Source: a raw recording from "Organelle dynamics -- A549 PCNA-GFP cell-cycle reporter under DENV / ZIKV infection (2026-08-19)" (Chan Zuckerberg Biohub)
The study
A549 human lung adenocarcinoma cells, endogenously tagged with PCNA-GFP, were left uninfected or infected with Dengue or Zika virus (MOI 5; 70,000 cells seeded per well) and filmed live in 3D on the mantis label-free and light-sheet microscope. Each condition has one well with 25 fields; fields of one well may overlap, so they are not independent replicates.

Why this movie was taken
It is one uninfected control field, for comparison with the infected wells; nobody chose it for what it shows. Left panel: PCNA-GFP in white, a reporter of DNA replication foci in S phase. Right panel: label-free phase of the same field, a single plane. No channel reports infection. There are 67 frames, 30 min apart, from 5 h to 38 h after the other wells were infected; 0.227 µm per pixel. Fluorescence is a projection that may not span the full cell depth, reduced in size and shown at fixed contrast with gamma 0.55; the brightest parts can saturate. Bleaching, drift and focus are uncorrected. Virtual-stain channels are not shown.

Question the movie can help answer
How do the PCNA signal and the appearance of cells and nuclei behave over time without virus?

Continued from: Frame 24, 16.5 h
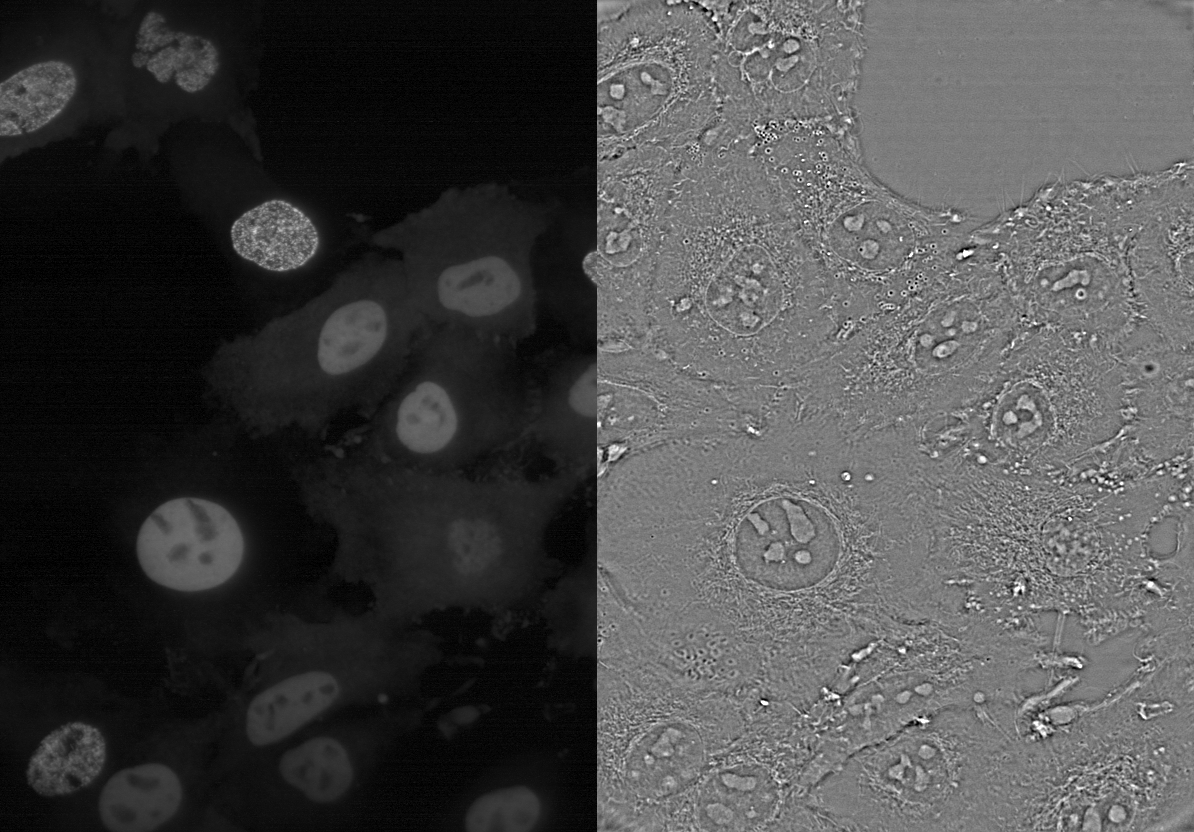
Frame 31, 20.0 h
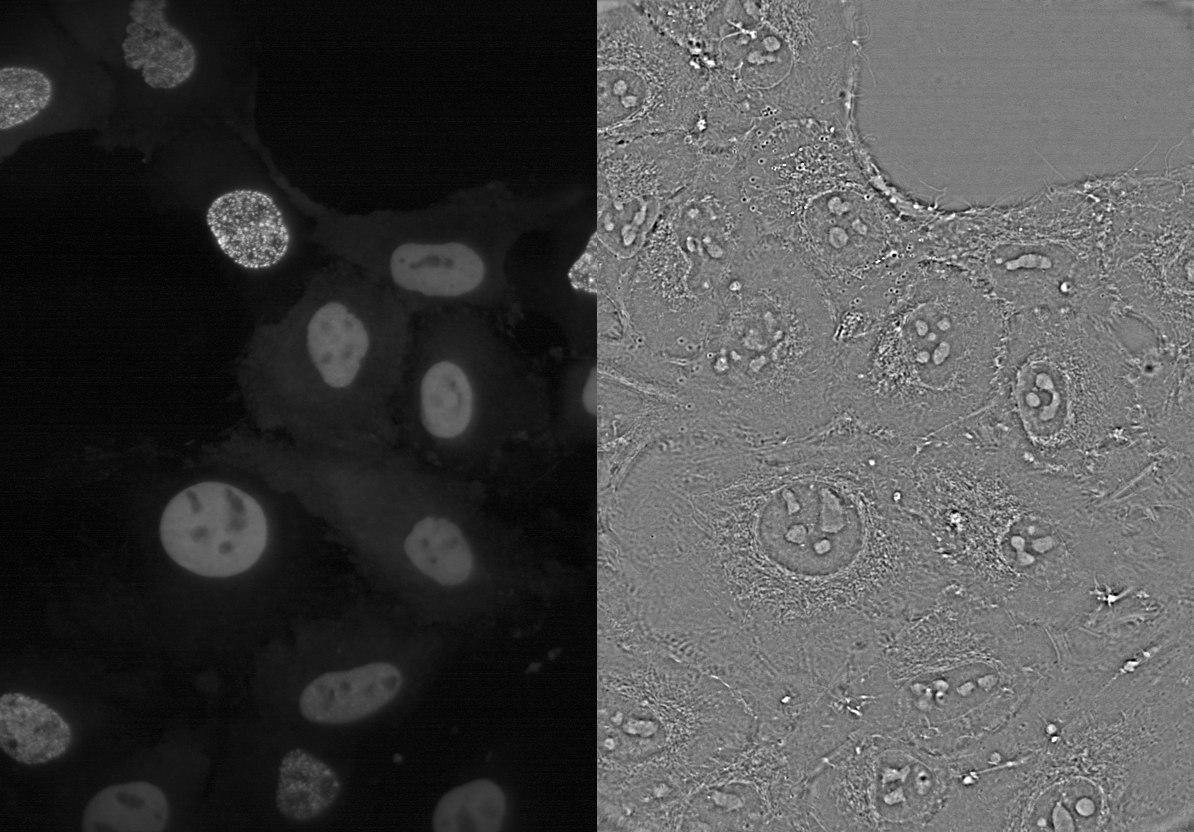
The unlabelled part of the population is also cycling. A large flat cell beside the replicating lobed nucleus loses its distinct nucleoli by 17.5 h and rounds on retraction fibres at 18.0 h. At 18.5 h it is two separating daughters, and by 19.0 h both have flattened around nuclei with nucleoli, so lack of PCNA-GFP signal does not mean quiescence.

The right-hand daughter, at mitotic exit at 16.5 h, steadily recovers nuclear PCNA while its many small nucleoli give way to a few large ones, probably by fusion and renewed ribosomal transcription. It stays focus-free, as expected in early G1.

One lower nucleus gains foci at 19.5 h and more by 20.0 h, entering S phase. It is one of the pair that divided near 14 h, so its G1 lasted about 5.5 h; its elongated sister remains diffuse. The nucleus replicating since 6.5 h now has fewer, coarser foci, consistent with progress toward late S after 13.5 h. The large round nucleus is still free of foci, favouring arrest or a very long gap phase.

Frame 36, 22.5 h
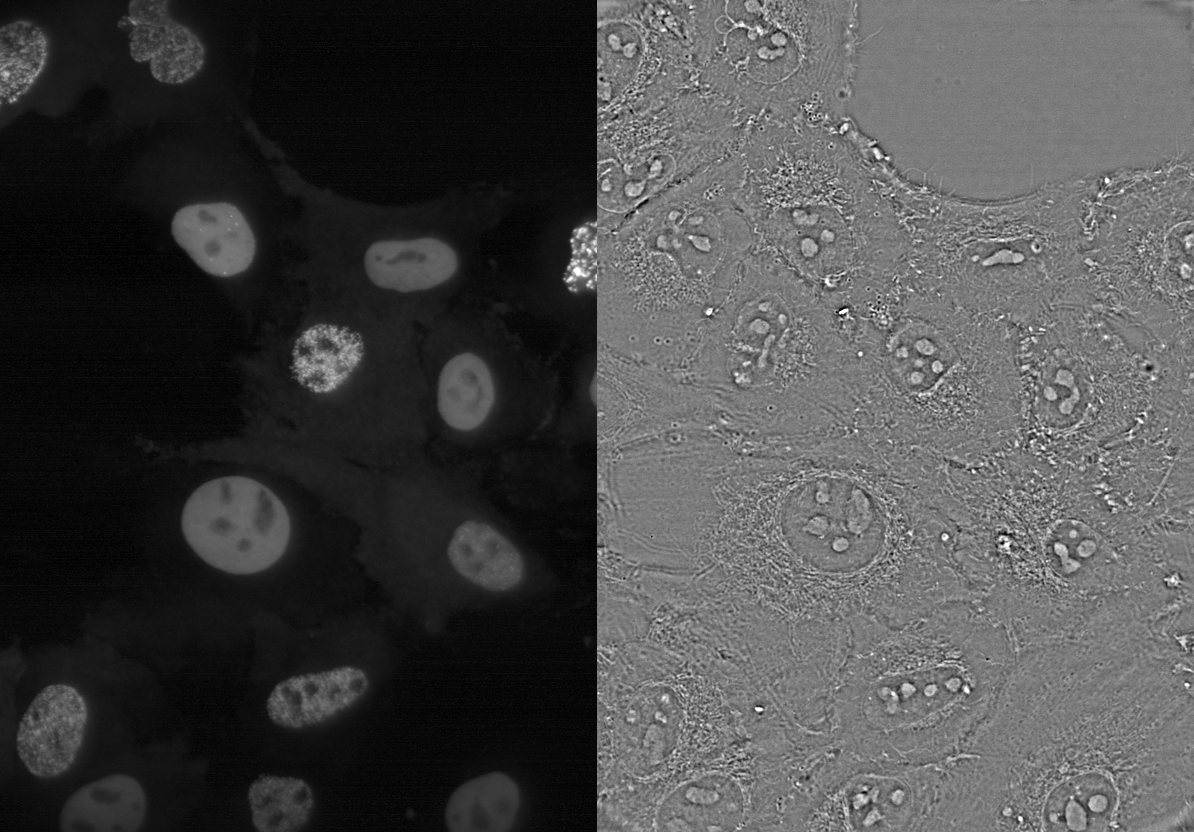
The lobed cell finally completes replication, about 16 h after its first foci at 6.5 h. Its foci become coarser and sparser through 21.5 h. By 22.0 h they are isolated bright clusters against a brightening nucleoplasm, and by 22.5 h only tiny puncta remain in diffuse PCNA. Clamp release at the end of S phase is therefore abrupt even after this slow S phase, and the cell is probably now in G2.

Meanwhile three cells enter S phase. The central nucleus shows faint foci at 20.5 h and strong ones by 21.0 h, as clamps load at newly fired origins. It is one of the daughters born at about 11 h, so its G1 lasted about 9.5 h, yet its sister remains diffuse. The elongated lower nucleus also starts by 20.5 h, about an hour after its sister, suggesting similar inherited timing. Sisters therefore can stay in step or diverge. The right-hand daughter becomes finely punctate at 22.5 h, some 6 h after mitosis.

A daughter from the 13.5 h division right of centre also remains diffuse, as does the large round nucleus, now focus-free for 17.5 h.

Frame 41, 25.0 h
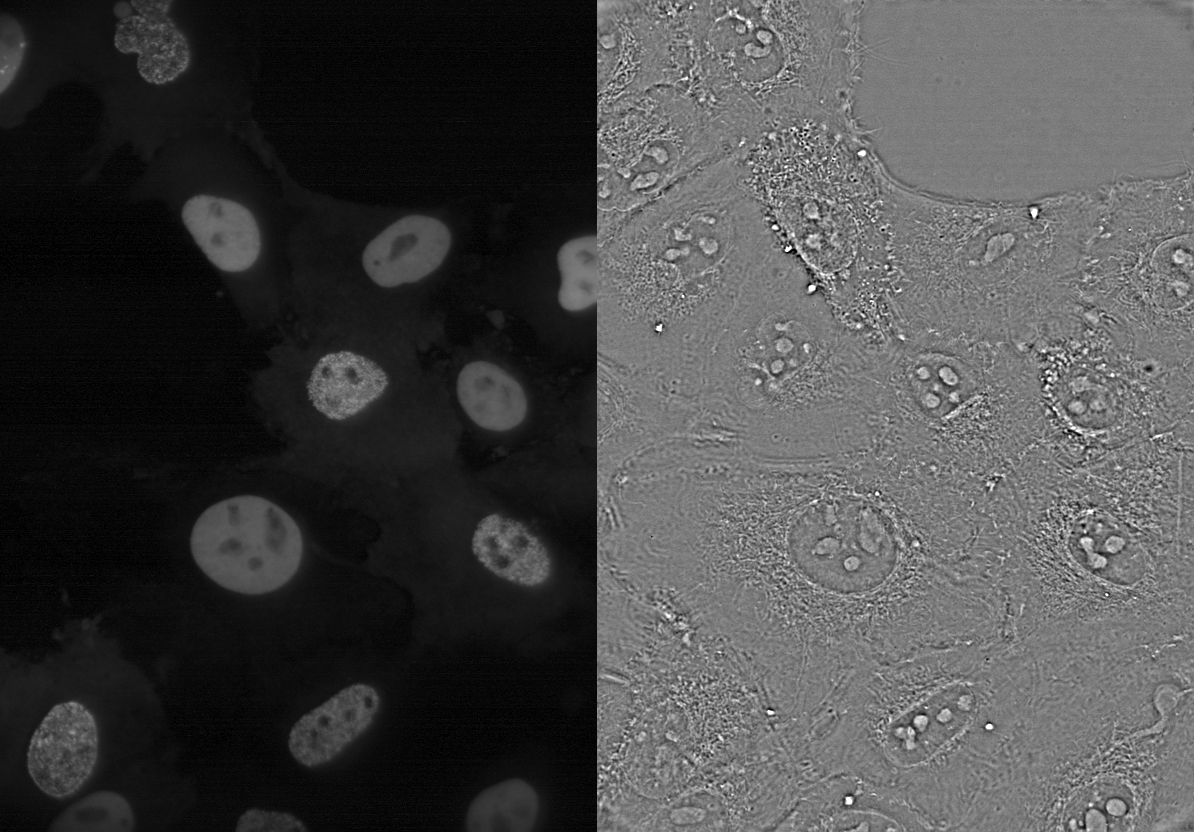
Two more cells finish replication while recent S-phase entrants advance. The right-edge nucleus holds large, bright clusters until 23.0 h, but by 23.5 h its PCNA is smooth and bright throughout the nucleoplasm, so clamp unloading again takes half an hour or less. The top-left nucleus follows, keeping coarse foci to 24.5 h and only a few puncta at 25.0 h.

The right-hand daughter's faint foci strengthen by 23.0 to 23.5 h, confirming S-phase entry. In the central nucleus, PCNA changes from strong granules separated by dark gaps to a finer, more even mesh, probably as newly fired origins spread replication through more of the euchromatin.

The formerly lobed cell loses its last puncta by about 24.0 h and narrows, its granular cytoplasm drawing in. After roughly 3 h in G2 it may be nearing mitosis, but its nucleus and nucleoli are intact, and a neighbour with diffuse PCNA also contracts, so retraction alone is not proof. The large round nucleus remains focus-free after 20 h.

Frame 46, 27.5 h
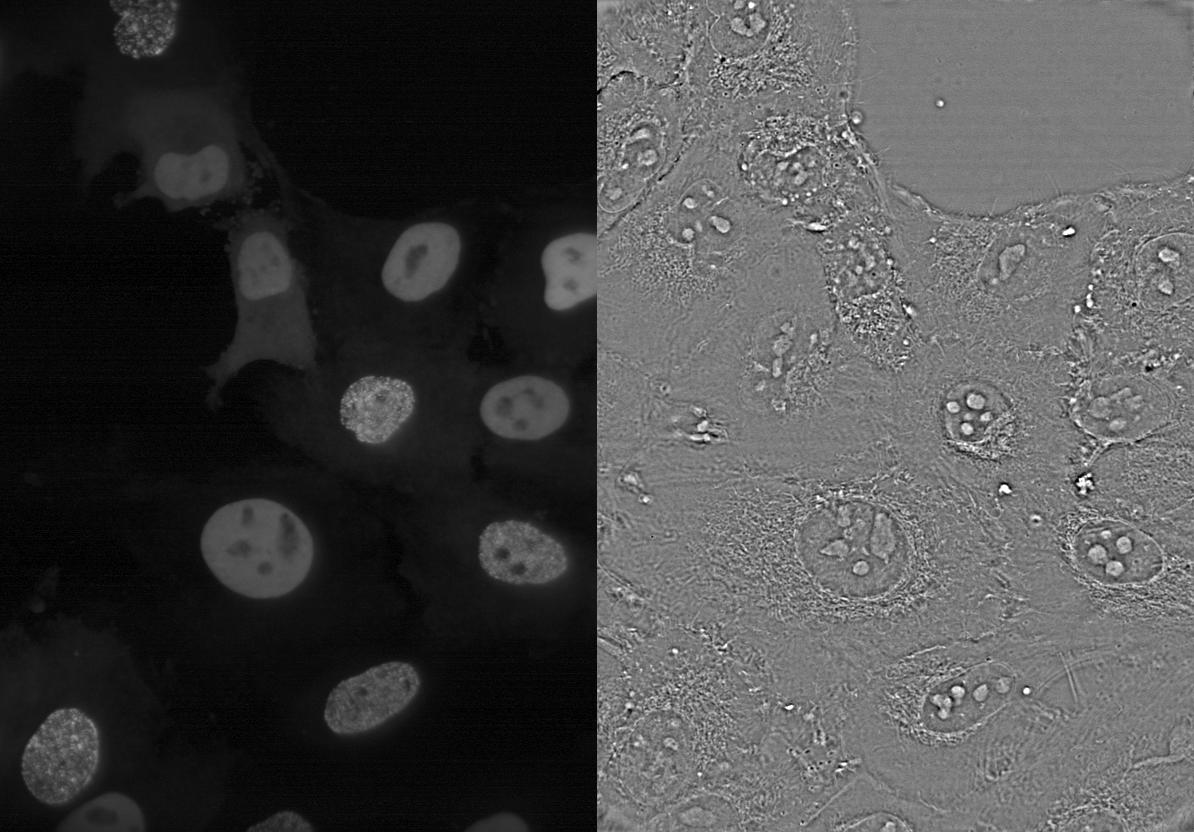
The formerly lobed cell divides, confirming that its retraction at 25.0 h preceded mitosis. By 25.5 h it has rounded on retraction fibres and PCNA fills it, as expected once the envelope breaks down. At 26.0 h two daughters bleb side by side. By 26.5 h they are spreading, and dim nuclei stand out from cytoplasm that is still PCNA-rich, so import has resumed; contrast rises through 27.5 h, when the upper daughter's nucleus looks indented. After its roughly 16 h S phase, this cell spent only about 3 h in G2, so slow replication did not bring an unusually long G2 or prevent division.

The lobed nucleus at the top, probably the edge cell's multilobed daughter, develops coarser, more separate foci, consistent with later S phase. The central and right-hand nuclei keep replicating, with dense foci. The right-edge nucleus stays smooth and bright 4 h after its foci vanished, so its G2 is already longer than most here. The large round nucleus remains unchanged.

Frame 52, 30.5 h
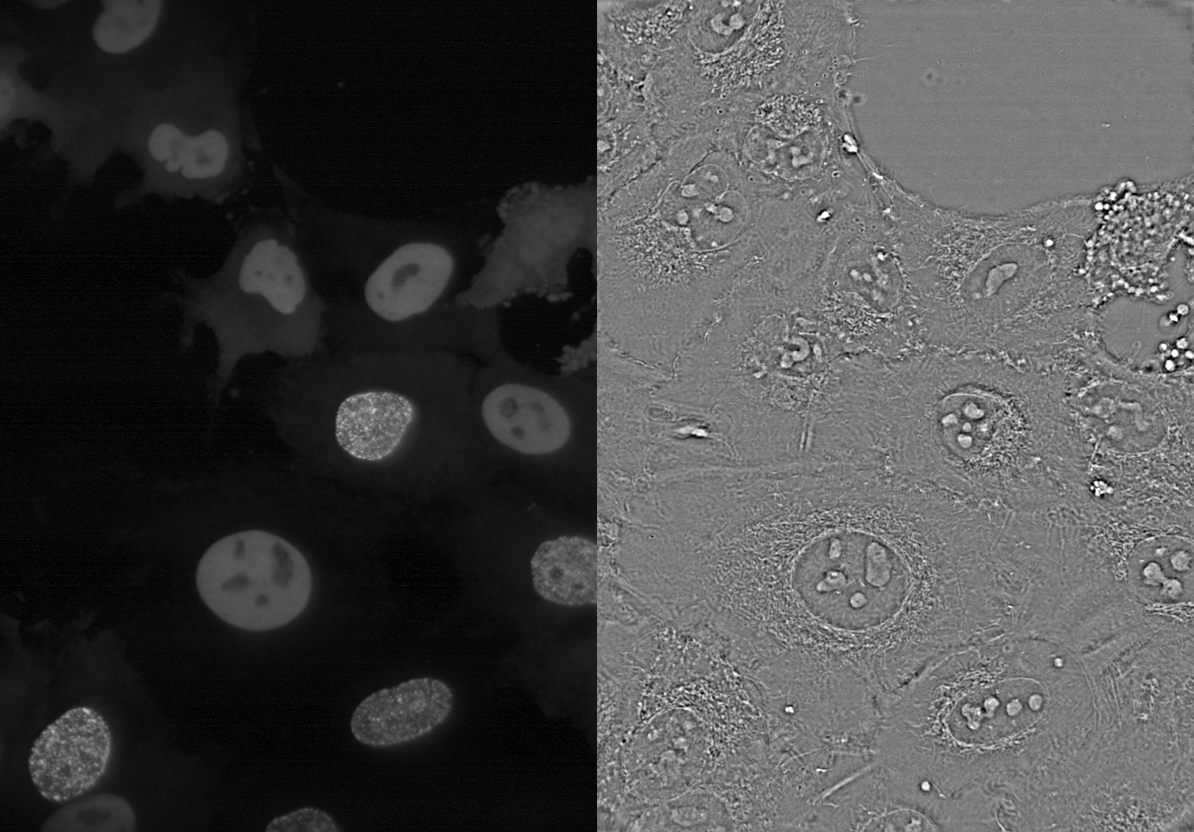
The right-edge cell ends its long G2 and enters mitosis. Its nucleus is smooth at 28.5 h and mottled by 29.0 h, perhaps as chromatin condenses. By 29.5 h the cell is round on retraction fibres and PCNA fills it, consistent with envelope breakdown. With foci gone since 23.5 h, its G2 lasted about 5.5 to 6 h. It elongates at 30.0 h, then blebs heavily at 30.5 h beside a second PCNA-positive body at the field edge. These are probably daughters in cytokinesis, but no nucleus has re-formed and death after mitosis remains possible.

The multilobed daughter at the top keeps coarse foci to 29.5 h and is diffuse at 30.0 h. If it is the same nucleus, its S phase lasted about 16.5 h.

The recent daughters gain nuclear PCNA contrast as they spread, yet their nuclei become more lobed or indented. This later change suggests mechanical reshaping, perhaps of chromatin still decondensing, as well as any mitotic error. The central nucleus keeps replicating, and the large round one stays diffuse.

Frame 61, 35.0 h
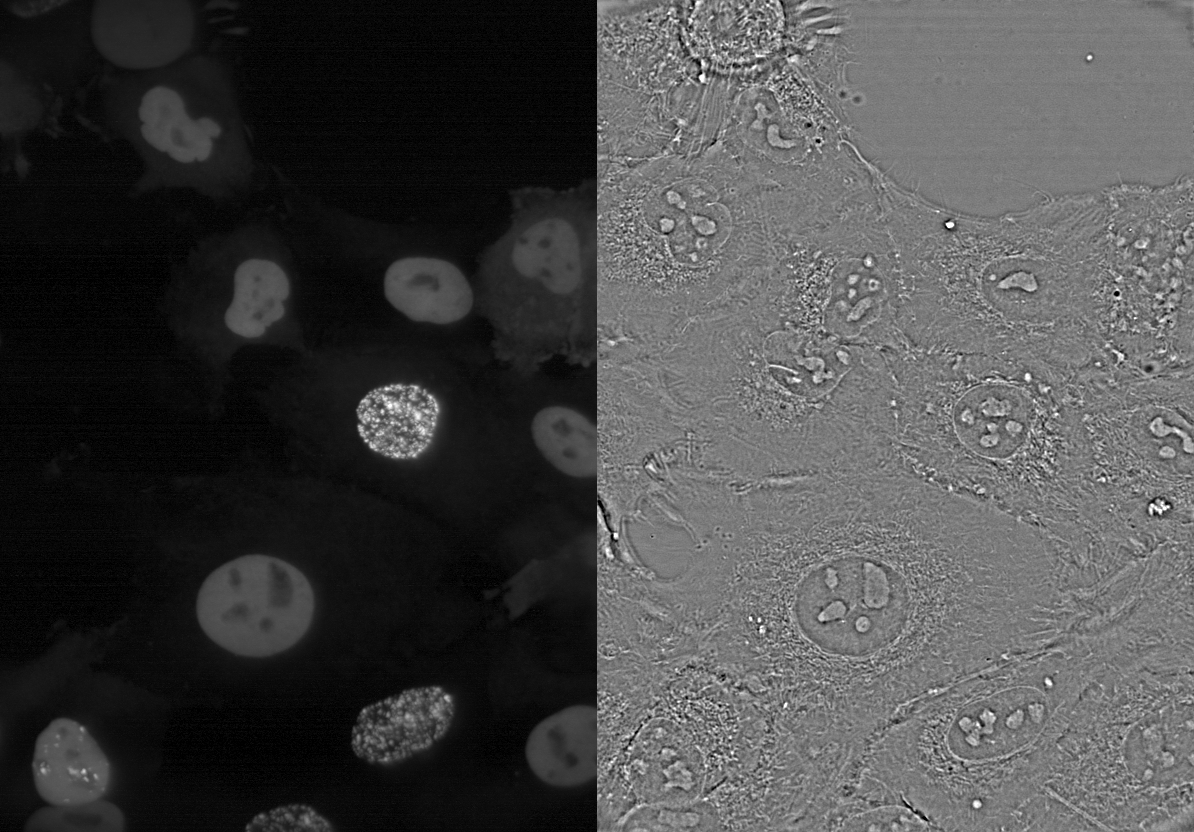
The right-edge cell survives mitosis, ruling out the death I left open at 30.5 h. It still blebs at 31.0 h, but a dim nucleus with nucleolar gaps has already re-formed, and by 32.0 h the cell has flattened. PCNA contrast then rises, as nuclear import continues in early G1.

The top cell, probably the edge cell's multilobed daughter, goes from an intact nucleus at 34.5 h to a round body on retraction fibres at 35.0 h, with PCNA dispersed through it as expected after envelope breakdown. Foci had gone by 30.0 h, so its G2 lasted roughly 4.5 to 5 h; its abnormal nucleus did not block mitotic entry.

The lower-left nucleus finishes replication: foci coarsen by 34.0 h and only a few bright clusters remain in brightening nucleoplasm at 35.0 h. Its foci first appeared at 13.5 h, so this S phase lasted about 21.5 h, the longest here. The central and elongated nuclei also coarsen, consistent with mid to late S after about 14 h.

Other cells do not re-enter S phase. The central cell's second daughter and one daughter from right of centre have stayed focus-free for about 24 and 21.5 h since mitosis, and the large round nucleus for 30 h. The first two are probably in a prolonged G1 or quiescence. The daughters born near 26 h are also still diffuse.

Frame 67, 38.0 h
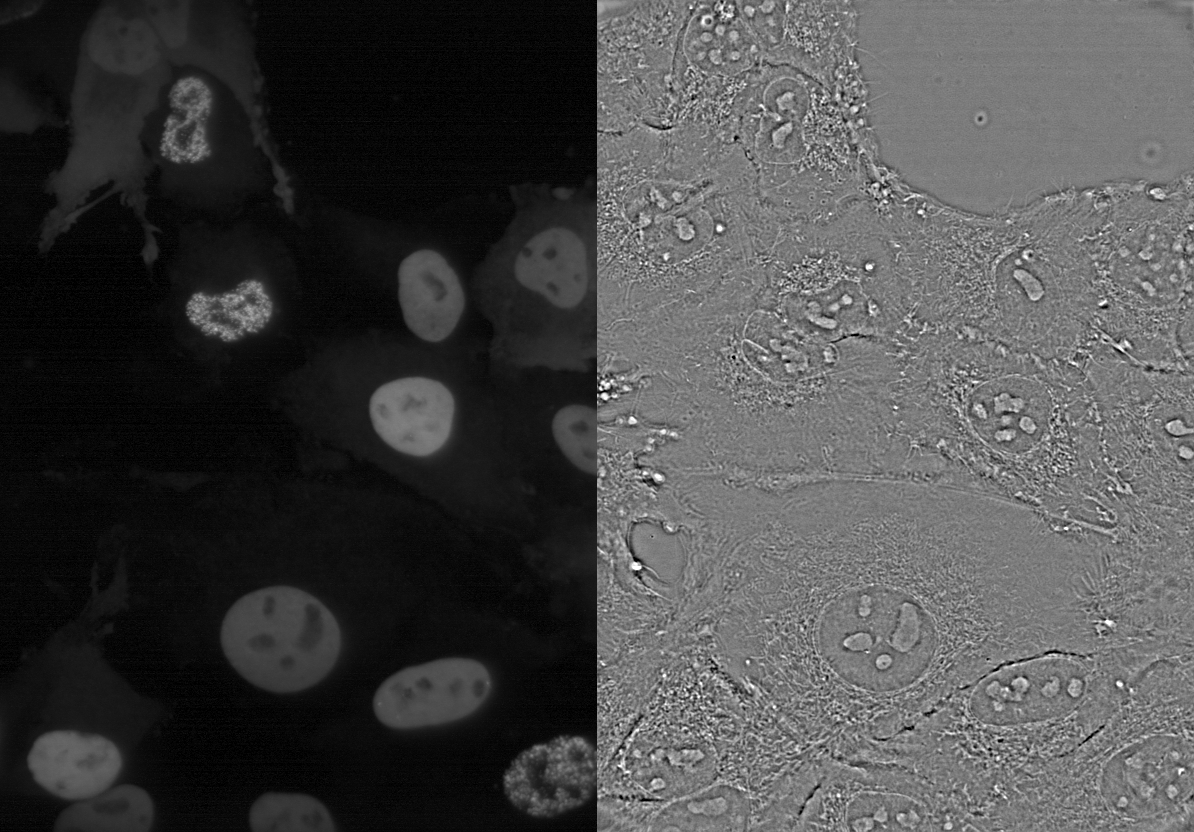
Both daughters born near 26 h enter S phase together. Their indented nuclei are diffuse at 36.0 h and punctate by 36.5 h, giving a G1 of about 10 h. This synchrony suggests inherited timing, and their altered shape has not prevented clamp loading. A diffuse lower-right nucleus follows, becoming mottled at 37.5 h and clearly punctate at 38.0 h.

At the other end of S phase, the central nucleus condenses its PCNA into bright, separate clusters at 36.5 h, then releases nearly all of it by 37.0 h. The elongated nucleus and its sister at the lower field edge thin to scattered foci at 36.5 h and are diffuse by 37.0 h, so this pair left S phase within half an hour of each other. All three spent about 16 to 17 h replicating, so long S phases recur here without virus.

The probable multilobed daughter completes mitosis: two bodies appear at 35.5 h, bleb and re-spread, and by 38.0 h two dim nuclei with nucleoli have re-formed as import resumes.

Not every cell cycles. The central cell's other daughter and one from right of centre are still focus-free about 27 and 24.5 h after mitosis, probably quiescent, and the large round nucleus and a small lower-left neighbour have been diffuse for all 33 h.

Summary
PCNA-GFP follows DNA replication: it is diffuse in gap-phase nuclei, gathers at replication foci in S phase and disperses through the cell when the nuclear envelope opens at mitosis. These cells cycled independently throughout. At 5 h about half the labelled nuclei were replicating. Several finished, and labelled cells then divided at about 7, 10, 11, 13.5, 14 and 16 h. Their daughters blebbed, spread, re-imported PCNA and rebuilt nucleoli. New S phases began at 6.5, 10.5 and 13.5 h, and more followed at 19.5 to 22.5 h. Further divisions came near 26, 30 and 35.5 h, and the daughters born near 26 h began replicating at 36.5 h. Among cells that did replicate, G1 ranged from 3.5 to 10 h and G2 from 1 to 6 h. S phases followed from end to end lasted about 14 to 17 h, and one lasted 21.5 h. Foci usually vanished within half an hour, with a few puncta sometimes lingering. Not all cells cycled: two nuclei stayed focus-free for all 33 h, another for over 20 h until it reached the field edge, and two daughters for 24.5 and 27 h after mitosis.

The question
The movie answers this clearly for this field, but only partly for uninfected cells in general. Without virus, PCNA alternates between smooth and focal nuclear patterns and becomes cell-wide only around mitosis (12, 16.5 and 38 h show smooth, focal and post-mitotic nuclei together). Rounding and heavy blebbing were followed by re-spreading, and I saw no clear death. Nucleoli persist in interphase, and misshapen nuclei, long S phases and long focus-free periods also occur. These features alone therefore cannot indicate infection. Lasting rounding may be more informative: in one dengue-well field, rounded and fragmented bodies accumulate from about 21.5 h. Labelled divisions were fewer after 16.5 h; focus-free daughters, small numbers, partial synchrony from plating, crowding or light stress could explain that. Five of twelve long-tracked nuclei here never showed foci, against two of twenty-one in another field of this well, so fields differ. Nuclei at the edges are lost, and viral effects need more infected fields.

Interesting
1. The large round nucleus grew from about 20 to 25 µm across between 5 and 38 h, roughly a quarter in diameter, while its summed PCNA signal fell by over 40 percent from its 11 h peak. Growth without visible S phase or mitosis suggests senescence-like or G2 arrest, possibly in a polyploid cell; PCNA falls in other cells that leave the cycle (PMC5464964). Spreading could also flatten it, and bleaching or an incomplete projection could lower the signal. DNA content, p21, cyclin B1 and 3D volume would test this.

2. Both daughters of the edge cell re-formed lobed nuclei, suggesting a fault in their shared mitosis. The multilobed one (12 and 16.5 h) replicated in all visible lobes for about 16.5 h and later divided. Perhaps its lobes share S-phase signals and its checkpoints tolerate the defect. Its track is continuous, though partly cut by the field edge, so confidence is fairly high. Labelled histone and lamin, then karyotyping, would show whether chromosomes were missegregated.

3. Sisters can match or split. The pair born near 26 h began S phase within the same half hour, and the pair born near 14 h began an hour apart and finished within the same half hour. Yet of the pair born near 11 h, one replicated after 9.5 h and the other never did in 27 h. In other A549 cultures about a fifth of cells lower CDK2 activity after mitosis in a p21-dependent way (PMC11876327), which could explain the split. Confidence is high for the divergence and low for the cause; p21 and CDK2 reporters across many tracked sisters would test it.

